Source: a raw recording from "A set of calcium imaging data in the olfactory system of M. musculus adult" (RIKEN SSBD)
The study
In vivo two-photon GCaMP imaging of the adult mouse olfactory system, covering sensory neuron cell bodies, their axon terminals in glomeruli, and mitral/tufted cell dendrites and cell bodies. The collection was made to compare activity during nasal airflow and during odors at several dilutions.

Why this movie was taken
It is trial 1 at airflow rate 300 (probably mL/min) in field posterior3, one of repeated trials at several rates in this field. It films mitral/tufted cell dendrites in olfactory bulb glomeruli of a living mouse; GCaMP (variant not recorded) brightens when calcium rises. Both panels show the same 509 x 509 µm field, 1.99 µm per pixel. Left: fluorescence in gray, fixed contrast, lightly smoothed. Right: dF/F against the mean of 0-9 s, 4 µm blur: black no change, red +30%, yellow +80%, white +150% or more, blue -25%, cyan -50%. There are 104 frames, 0.429 s apart, from 0.0 to 44.2 s, each a 3-frame running mean. Stimulus times are not recorded; an onset near 13 s is only inferred from sampled trials of the series, and the end is unknown. There is no motion or bleaching correction, and detector offset is not subtracted. Sniffs are not resolved; fast flicker or banding may be aliasing.

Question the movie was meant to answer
Does calcium in mitral/tufted cell dendrites change during nasal airflow at this rate and, if so, where, when and in which direction?

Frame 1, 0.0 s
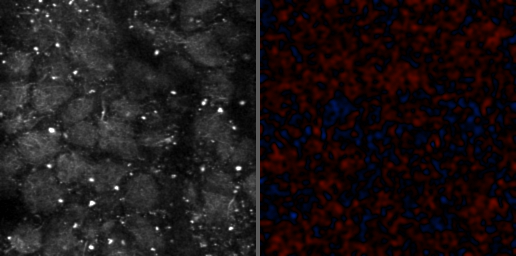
The tissue is the glomerular layer of the olfactory bulb, where mitral and tufted cells spread the tufts of their apical dendrites. They form the rounded, faintly fibrous domains here, many roughly 60-90 µm across, separated by darker gaps where periglomerular cells and other unlabelled tissue probably lie. From other work, each glomerulus collects axons of sensory neurons expressing one odorant receptor. Their glutamate depolarises the tufts, letting calcium in through NMDA receptors and voltage-gated channels, while local interneurons inhibit both the sensory terminals and the tufts. GCaMP therefore reports excitation directly but inhibition only as loss of ongoing calcium. Some olfactory sensory neurons also respond to mechanical force, so airflow alone might excite certain glomeruli and, through lateral circuits, suppress others.

The dendrites now appear to be at rest, before the inferred onset. GCaMP is dim but visible in most tufts, and dF/F is weak and mottled, with no glomerulus strongly active. One tuft left of centre sits coherently slightly below its own 0-9 s mean, so its calcium may fluctuate spontaneously; that mean includes this moment, so the dip is not evoked inhibition. The compact bright spots could be small labelled somata, dendrites in cross-section or autofluorescent deposits; brightness alone does not indicate activity.

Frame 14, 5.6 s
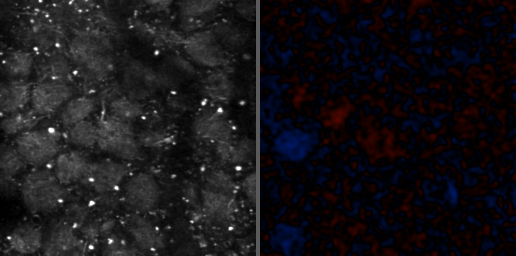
The tufts are still in ongoing activity, well before the inferred onset, and individual glomeruli drift above and below their own means at different times. The tuft left of centre, low during the first two seconds, is now slightly above its mean. Its larger neighbour toward the centre dipped at about 1.7-2.1 s and is now faintly raised. The lower-left corner tuft went from low to high at about 2.1 s and back to low, while a far-left tuft has been low since about 4.7 s. This supports spontaneous fluctuation as the reading of the first dip.

Each change fills much of one glomerular domain, suggesting that its dendrites share a drive. In other work, sister mitral and tufted cells are synchronised by common sensory input, glutamate spillover and gap junctions; breathing-linked input, aliased here, could also contribute. Averaged over a tuft, these shifts stay below about 10% and are brief, so an airflow response must be larger, longer or repeatable.

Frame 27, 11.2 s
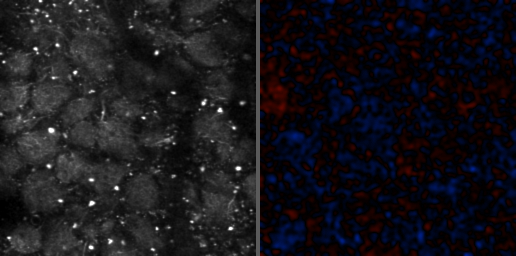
The tufts remain in spontaneous, glomerulus-by-glomerulus activity, with no airflow response yet. The left-edge tuft switches from below its mean at 7.3 s to above it by 8.6 s and is still raised, so its dendrites have held extra calcium for about 2.5 s. The far-left tuft that was low at 5.6 s recovers, rises slightly by 7.3-8.6 s, then falls again. The large central tuft goes from faintly raised to slightly low by 10.3 s.

While the left-edge tuft was rising, the tufts above and beside it were low. Short-axon and periglomerular cells can produce such opposition by lateral inhibition, but one episode among independently drifting neighbours cannot show it.

I called these shifts brief, but the lower-left corner tuft is low in most frames from 5.6 to 11.2 s, so duration alone is a weak criterion. An airflow effect should be larger, or begin in several glomeruli together.

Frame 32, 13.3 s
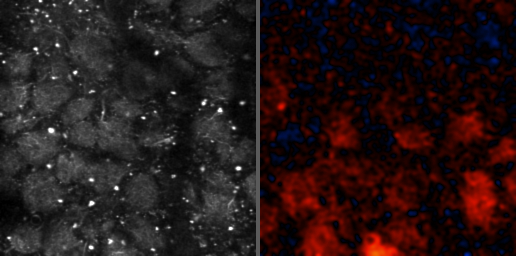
The mitral/tufted tufts now take up calcium together, the first event to meet both criteria set earlier: larger changes and a shared start. Up to 12.9 s they mostly drift as before; the lower-left corner tuft rises alone by 12.4 s and fades again. By 13.3 s at least half a dozen glomeruli across the lower half have risen, most by about 10-20% and one at the bottom edge by roughly 35%. The three-frame averaging leaves about one frame of doubt, so onset is near 13.3-13.7 s, matching the inferred airflow onset.

The rises fill individual tufts while most upper glomeruli stay near baseline, so focus drift or motion is an unlikely cause. Airflow probably excites some sensory axons mechanically, and their glutamate depolarises these tufts; in other work about half of all glomeruli receive airflow-driven sensory input, in receptor-specific amounts (reviewed in PMC13116878). A deeper sniff, arousal or trace odour could do the same. The large central tuft returns from low to near baseline without a clear rise. The low tufts at left and upper right were already low before onset, so evoked inhibition is not shown.

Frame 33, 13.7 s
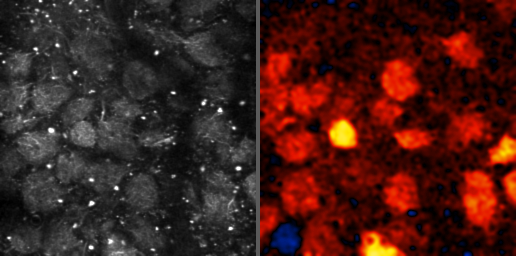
The airflow response, if that is what this is, now recruits tufts across the field. Calcium in the small tuft left of centre climbs from about 20% to over 80% above baseline, the bottom-edge tuft strengthens, and upper-half tufts that were near rest join at roughly 20-40%. The far-left tuft reverses from low to raised. This probably reflects strong glutamate release from sensory axons, amplified by NMDA receptors and calcium channels; unequal amplitudes would fit receptor-specific mechanosensitivity or different levels of local inhibition.

The earlier lower-half pattern now looks partly like timing: if lines are scanned downward, an onset mid-frame would appear there first, so it need not mean a spreading wave. The large central tuft still stays near baseline amid responders, arguing against a general focus shift.

The lower-left corner tuft falls below its mean as its neighbours are active, the first candidate for evoked lateral inhibition. It has dipped spontaneously before, so persistence is needed.

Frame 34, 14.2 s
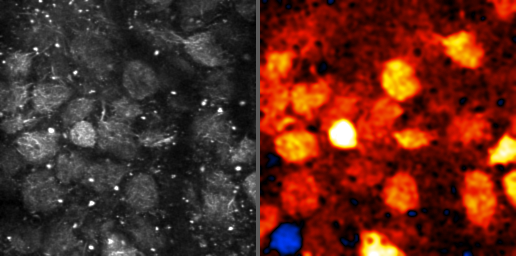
The tufts have taken on their calcium abruptly, and the differences between glomeruli are now plain. The small tuft left of centre climbs from about 85% past the 150% display limit, while the upper-central, upper-right and left tufts roughly double to about 50-70%. Much of this apparent loading is averaging: the upper-central tuft gains about a third in each of three frames, which is what a three-frame mean makes of a rise completed within about half a second. Lower-half tufts gain less now because they were scanned after onset in the preceding frame. The small tuft probably receives the strongest sensory drive or the weakest local inhibition.

The large central tuft now rises by about 20-25%, so it is weakly responsive or picks up neighbouring neuropil, not silent as I suggested.

The lower-left corner tuft loses calcium further, reaching roughly -20% across its whole domain and passing well beyond its pre-onset dips of about 7%. This strengthens the case for evoked suppression, either through short-axon and periglomerular cells or because its own sensory axons fire less.

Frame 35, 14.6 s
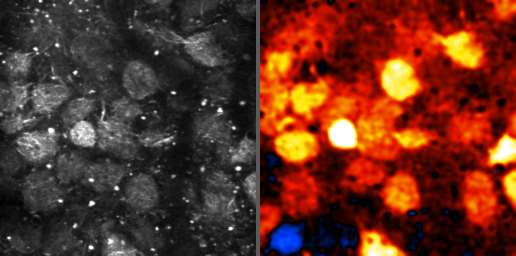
The tufts are moving out of their shared rise and into responses that differ in timing. The large central tuft is the late recruit: calcium climbs from about 20-25% to nearly 50% above baseline, patchily but across its whole domain. I called it weakly responsive or contaminated by neighbouring neuropil, but this looks like a response of its own. Neighbours at the same scan height rose earlier, so scan timing cannot explain its lag; weaker sensory drive building over successive sniffs, or early feedforward inhibition, might.

The upper-central and left tufts still gain calcium, to roughly 75-105%, whereas most lower-half tufts level off and the lower-right one eases slightly. A fast onset reaching the lower lines one frame earlier, then smeared by averaging, would produce much of that difference.

The lower-left corner tuft is still emptying, to about -23%. Tissue beside it gained about 10% from 13.3 to 14.2 s and now slips weakly below its mean: a brief excitation, then perhaps suppression. Persistent loss amid excitation favours evoked inhibition or withdrawn sensory drive, but the neighbouring dip is still too small to count.

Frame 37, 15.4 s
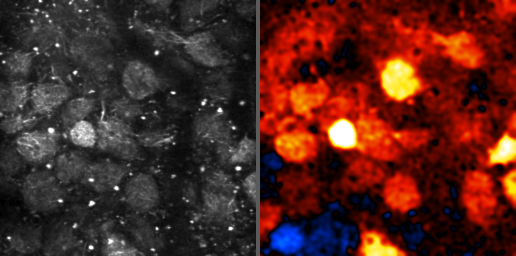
The tufts are now separating into transient and sustained responders. Calcium in the upper-right tuft falls from roughly 80% to 45% above baseline, the left tufts lose over a third of their rise, and the tuft just right of the large central one drops from about 65% to 25%. The upper-central and right-edge tufts decline little, and the small tuft, beyond the display limit, eases only slightly in its underlying fluorescence. The large central tuft peaks at about 50% by 15.0 s and then eases, so its lag was brief.

Calcium is probably being cleared faster than it enters as sensory axons adapt or interneurons curb their glutamate release; a pause between sniffs or the end of airflow could do the same.

The dim domain beside the lower-left corner tuft now falls coherently to about -8%, while the corner tuft reaches -25%. I called this dip too small to count; it is still small but now exceeds that domain's quiet pre-onset drift. Lateral inhibition fits, although a fading diffuse neuropil signal could add to it.

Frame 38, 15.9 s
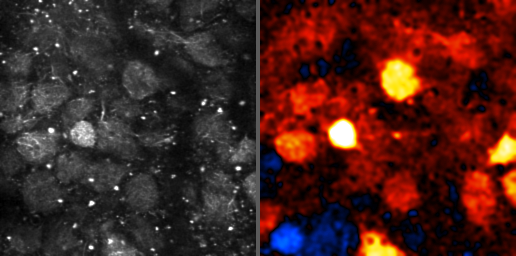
The large central tuft, the last to be recruited, is now among the first to empty. Its calcium falls from about 40% to roughly 20% above baseline across the whole domain, so its response lasted only about a second. That weakens my idea of weak drive building over successive sniffs; a single delayed burst, cut short by local inhibition or by the end of a sniff, fits better. The adjacent small tuft stays beyond the display limit, so spillover from it cannot explain the central rise and fall.

The upper-left, upper-right and lower-central tufts also lose calcium, as does the diffuse neuropil between glomeruli. The upper-central, right-edge and bottom-edge tufts hold most of theirs, and the far-left tuft eases only slightly. Sustained sensory input to these glomeruli probably continues, so airflow need not have stopped.

The lower-left corner tuft and its neighbour stay suppressed, at about -25% and -8%. Lateral inhibition remains plausible, though fading neuropil may deepen the weaker dip.

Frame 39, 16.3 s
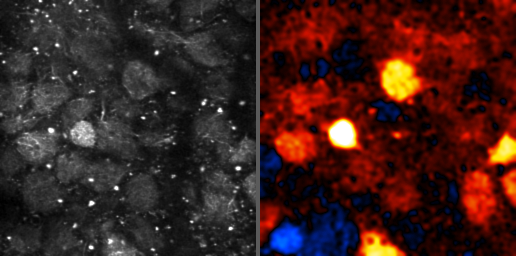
The briefly recruited glomeruli are nearly back to rest, while a smaller set keeps its calcium. The large central tuft falls from about 20% to 10% above baseline and the lower-central tuft fades similarly. Halving in one frame is fast enough that calcium entry has probably almost stopped, with extrusion and GCaMP unbinding setting the pace. The upper-central, right-edge and bottom-edge tufts stay high and the far-left tuft slips only a little, so sensory drive to some glomeruli probably continues. The small tuft is still beyond the display limit.

A small tuft between the upper-central and large central tufts, another transient responder that reached about 45% at 14.6 s, now undershoots to roughly -5% as one patch. Interneurons driven by its highly active neighbour could be inhibiting it, or its own strong burst may have left sensory terminals depressed. However, the dip is within the spontaneous range, and fading neuropil could expose it, so it must persist to count. The lower-left corner tuft remains low, making its suppression the more convincing case.

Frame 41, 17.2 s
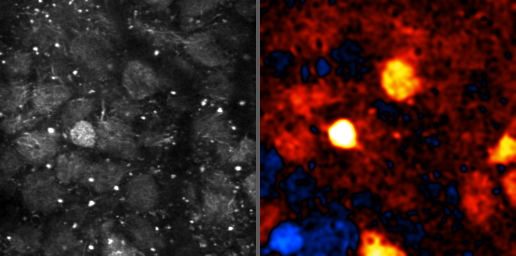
The tufts still holding calcium are thinning out: the far-left tuft now drops from about 40% to 25% above baseline, mostly after 16.7 s. I grouped it with the sustained responders, but it looks more like a slow decayer. The right-edge tuft falls from about 100% to 75%, and the upper-central and lower-right tufts ease too, while the bottom-edge tuft holds near 80% and the small tuft remains beyond the display limit. Sensory drive is probably adapting at different rates in different glomeruli rather than stopping everywhere at once.

The small transient tuft below the upper-central one fails the persistence test: its undershoot breaks up and weakens while its neighbour is still strongly active, so inhibition driven by that neighbour is less likely there.

The large tuft above the lower-left corner tuft, which had briefly gained nearly 30% at 14.2 s, finishes emptying and slides only to about -3%. That is within its earlier drift, so suppression is not shown to spread from the corner tuft, which stays at about -26%.

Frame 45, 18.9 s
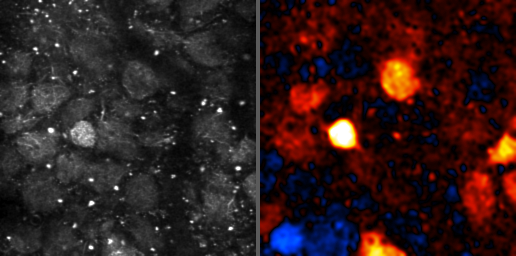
The mitral/tufted tufts have settled into a slow phase, with a few glomeruli still receiving input. Over 1.7 s the upper-central tuft slips only from roughly 70% to 55% above baseline. The large central tuft halved its rise in one frame, so calcium can be cleared much faster than this, and entry here probably continues as sensory drive slowly adapts. The right-edge and bottom-edge tufts hold most of their calcium, the small tuft remains near the display limit, and the far-left tuft fades.

Diffuse calcium between glomeruli also wanes, mostly after 18.0 s, while weak dips appear near the right side and return below the upper-central tuft. Fading neuropil could expose these without new inhibition.

The lower-left corner tuft stays near -26% throughout this fade, about 5 s into its dip, and its earlier drift of several percent has gone. A tuft held this still has probably lost nearly all its ongoing calcium signal, so deeper inhibition would no longer show. The large tuft above it stays within a few percent of baseline.

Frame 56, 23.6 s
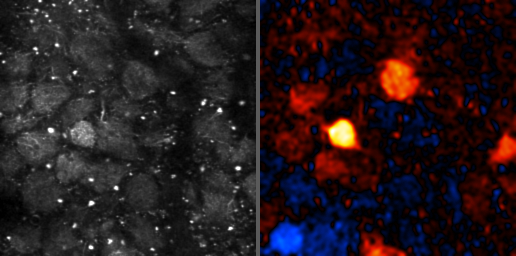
The mitral/tufted tufts that outlasted the initial response are still receiving drive, but it now fluctuates as it weakens. The lower-right tuft drops to about 10% by 21.0 s, refills to about 22% by 22.3 s, then falls to 6%. The right-edge, bottom-edge and upper-central tufts swing too, on a similar period of about 3 s but peaking at different moments. Refilling requires renewed calcium entry, so the decline is not simple clearance. The same swings return at nearly the same times in repeats of this trial, and tufts scanned lower in the frame mostly peak later. An airflow-locked rhythm, perhaps near two cycles per second and aliased by the slow scan, would explain this better than chance changes in sniff strength or local inhibition.

The bottom-edge, lower-right and right-edge tufts lose calcium together by 23.6 s, and the small tuft falls to about 120%. A shared fall suggests reduced common input, possibly the airflow ending, but earlier dips recovered, so this one must last.

The tuft just below the small one rises alone to nearly 20% at 23.6 s, beyond its pre-onset drift. The lower-left corner tuft stays near -26%, now about 10 s into its suppression.

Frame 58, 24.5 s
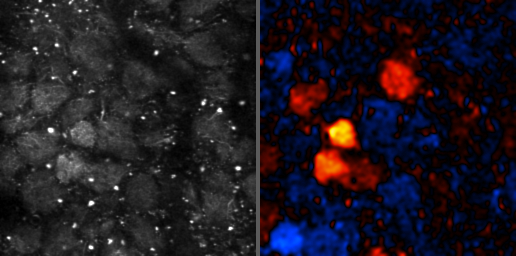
The mitral/tufted tufts that stayed active are now losing drive together, while one neighbour switches on. The common fall that began by 23.6 s has lasted, unlike the earlier dips. The small tuft drops from about 120% to 70% above baseline, the upper-central tuft from about 45% to 27%, and the right-edge tuft empties almost completely. Airflow has probably ended, about 10 s after the inferred onset, though weaker sniffing could look similar; repeats of this trial fall at the same time, which favours a timed end.

The tuft just below the small one climbs from nearly 20% to about 46%, filling its whole domain. Its gain is spread evenly over three averaged frames, so the underlying switch was probably abrupt. Its dendrites may be released from inhibition, or receive a sensory burst as the airflow stops. Opposite changes in adjoining tufts make focus drift or spillover unlikely, and the same tuft rises at about this moment in the repeats, so an off response is likely. In other work, some neurons around glomeruli also respond to odour offset (PMC3578271).

The large central and upper-left tufts slip below their means. The lower-left corner tuft stays near -25%, so any release from suppression has barely reached it.

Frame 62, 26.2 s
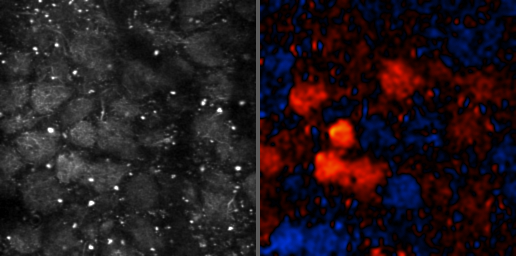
The mitral/tufted tufts are now changing hands: those driven by the inferred airflow keep draining while several others slowly fill. Calcium in the small tuft falls from about 70% to 40% above baseline and the upper-central tuft drops to about 20%, so sensory drive to them is still waning. The late-rising tuft below the small one stops climbing and eases to about 35%. Its right-hand neighbour climbs gradually from about 11% to 22%; this different timing suggests two glomeruli with separate inputs.

A tuft at the left edge below the far-left one also gains calcium, from about 8% to 16%, above anything it showed before onset. The tuft up and left of the small one, raised since the airflow response, refills slightly. Rebound from inhibition or altered sniffing may explain these gradual gains better than a sharp sensory burst.

The lower-left corner tuft begins recovering, from about -25% to -15%, as either lateral inhibition or withdrawn sensory drive would predict when airflow ends. Release is not general: a lower-central tuft sinks to about -8%, and the large central tuft stays slightly low.

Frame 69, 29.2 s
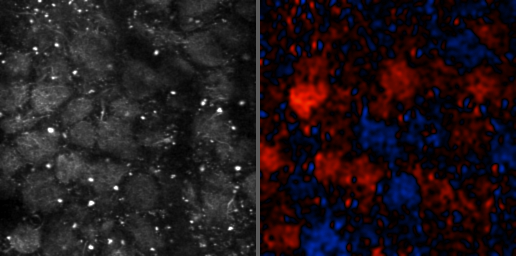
The strongest airflow-linked response has now ended. The small tuft left of centre drains from about 40% above baseline to under 10% by 28.8 s, losing about half of what remains between 27.5 and 28.3 s. Calcium entry there has probably fallen very low, leaving extrusion to finish the job. The upper-central tuft retains a weak 13-15%, and the late-rising pair below the small tuft also fades, after its right-hand member briefly refills near 28.3 s.

The lower-left corner tuft crosses baseline at about 27.0-27.5 s and reaches roughly +10%. Release from inhibition with rebound would explain this, although the tuft rose nearly as much spontaneously before onset. Its right-hand neighbour stays near -8%, so I should no longer treat the two as one suppressed pair; they probably have separate inputs.

The large central tuft sinks weakly to about -6%, while the tuft up and left of the small one holds about 25%. Activity is returning to independent glomerular drift, rather than to uniform rest.

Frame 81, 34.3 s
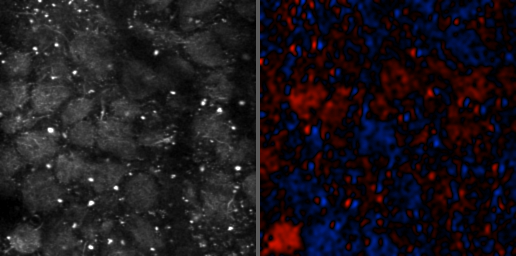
The glomeruli are mostly sinking back toward baseline, but the lower-left corner tuft runs the opposite way. Having been suppressed through the inferred airflow, it loads calcium from about 10% above its mean to roughly 30% at 32.6 s, then eases to about 18%. This is several times its pre-onset drift, and it peaks about 8 s after the driven tufts fell together. That is too slow for membrane rebound alone; probably its sensory terminals or dendrites stay less inhibited for several seconds, although renewed sniff-linked input could do the same. Repeats of this trial also overshoot to about 20-30% near 30-32 s, so the excess follows the suppression rather than chance.

The small tuft refills to nearly 20% by 30.5 s and fades over the next 2-3 s, so calcium entry there had not stopped for good. The right-hand member of the late-rising pair also peaks, near 31 s, then empties by 34.3 s. The lower-central tuft recovers toward baseline, whereas the large central tuft remains at about -5%, a dip within the spontaneous range.

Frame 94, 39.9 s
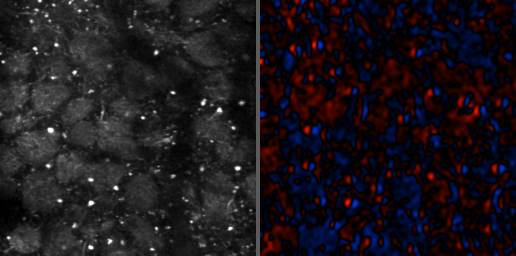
The mitral/tufted tufts are settling back into low-amplitude, independent drift, and the late rise in the lower-left corner tuft is finally running down. Its calcium refills slightly to about 22% above baseline at 35.2 s, falls to 9% by 36.9 s, partly recovers by 38.2 s, then thins to a patchy 4%. Those refills mean that calcium entry recurs, so the excess is not one slowly clearing load; intermittent sniff-linked input to a less inhibited tuft would fit. Its right-hand neighbour has nearly recovered, to about -3%.

The tuft directly above the small one fills to about 15-20% at 36.9-37.3 s while the tuft up and left is also raised at about 15%, and both fade by 39.9 s. The small tuft itself stays at rest, so their rise is not a return of the strongest airflow response. Other tufts change by only a few percent, so a shared drive such as a deeper sniff could be no more than local.

The large central tuft reaches baseline at 36.0 s, dips to about -5% at 36.9 s and ends near baseline, so its low state looks like fluctuation rather than lingering inhibition.

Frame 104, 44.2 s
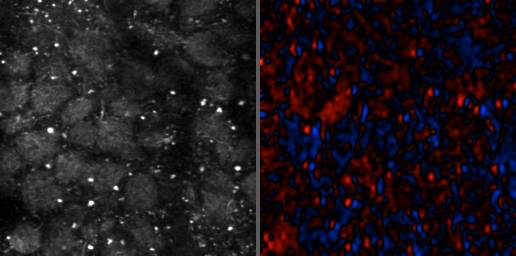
The mitral/tufted tufts end the trial in independent drift, not silence. The lower-left corner tuft refills to about 10% above baseline at 40.8-41.2 s, empties by 42.1 s and reaches about 10% again by 44.2 s, close to the size of its pre-onset swings. Intermittent sensory or sniff-linked input has therefore returned, and whatever held the tuft above its mean after airflow has worn off.

The tuft directly above the small one climbs on its own schedule, to about 11-14% at 43.3 s, while the large central tuft dips to about -8% and partly recovers and the small tuft stays near baseline. Lateral inhibition could oppose the first two, but they filled together near 14.6 s, so a fixed suppressive link is unlikely.

These shifts stay far below the main response. Near 13.3 s calcium rose in many glomeruli, either briefly or for about 10 s, and fell in the corner tuft for over 10 s. Repeats of this trial show the same rises and the same corner suppression at the same times. Airflow is therefore the probable cause of both, though which inputs suppress the corner tuft remains unknown.

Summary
Each glomerulus gathers sensory axons, whose glutamate depolarises mitral/tufted tufts and admits calcium, while interneurons restrain both axons and tufts. From 0 to 12.9 s, tufts drifted independently, by less than 10%. Near 13.3-13.7 s many gained calcium abruptly, and by 14.2 s the small tuft left of centre had passed the 150% display limit. The large central tuft peaked slightly late, near 50% at 14.6-15.0 s, and was down to about 10% by 16.3 s, like several other transient responders. The upper-central, right-edge, bottom-edge and small tufts stayed active, with swings of about 3 s, until 23.2-24.5 s, when they lost calcium together, probably because airflow ended. The lower-left corner tuft instead fell to about -20% by 14.2 s and was held at -25 to -27%, almost without fluctuation, from 15.0 to 24.5 s. It crossed baseline near 27 s and peaked at about 30% at 32.6 s. Two tufts below the small one filled between 23.6 and 26.2 s, the left one abruptly, then emptied. By 44.2 s the tufts had returned to low-amplitude drift.

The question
Yes, with the stimulus time inferred. Frames at 13.3-14.2 s show increases in many glomeruli across the field, and 16.3 s separates brief from sustained responders. Sustained increases last about 10 s and fall together at 23.6-24.5 s. A decrease is clearest in the lower-left corner tuft (14.2-24.5 s); weaker dips elsewhere overlap spontaneous drift or could reflect fading neuropil. Three repeats at this rate show the same onset, the same fall and the same corner suppression, so chance sniffing or arousal is an unlikely cause. Opposite changes in different tufts, with stable bright spots, argue against focus drift. Rates 50 and 200, one trial each, gave similar onsets, so the response is not specific to rate 300; with no no-flow trial, trace odour in the air remains possible. Stimulus times are unrecorded and sniffs unresolved. Without offset subtraction, response sizes cannot be ranked reliably between dim and bright glomeruli.

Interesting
1. The corner tuft lost calcium for over 10 s while others were excited, then overshot; both recur in repeats. In the trial at rate 50, its suppression outlasted the excitation of the visible tufts by several seconds, so inhibition driven by those tufts is not a sufficient account. Reduced sensory glutamate is as likely; in other work, suppressed mitral/tufted calcium nearly always came with suppressed glutamate input (PMC8059884). The decrease is convincing; its mechanism is uncertain. Image glutamate and tuft calcium together, and silence short-axon cells.

2. The large central tuft emptied within about two seconds beside the small tuft, which stayed active for about 10 s. Feedforward inhibition or rapidly adapting input could shape this brief response. Brief and sustained tufts keep their identities across repeats, but the central tuft's late start is weaker or absent there and should not be stressed. Faster imaging with recorded sniffing and local GABA receptor blockade could test this.

3. Two adjoining tufts below the small one rose as driven tufts faded (23.6-26.2 s), the left one first. The left one also rises near 24 s in every repeat, and in the rate-50 trial, where the small tuft had already largely faded. This suggests a response to airflow ending rather than release from that neighbour. Confidence is moderate for the left tuft and low for the right. Vary airflow duration and see whether the rises follow its end.

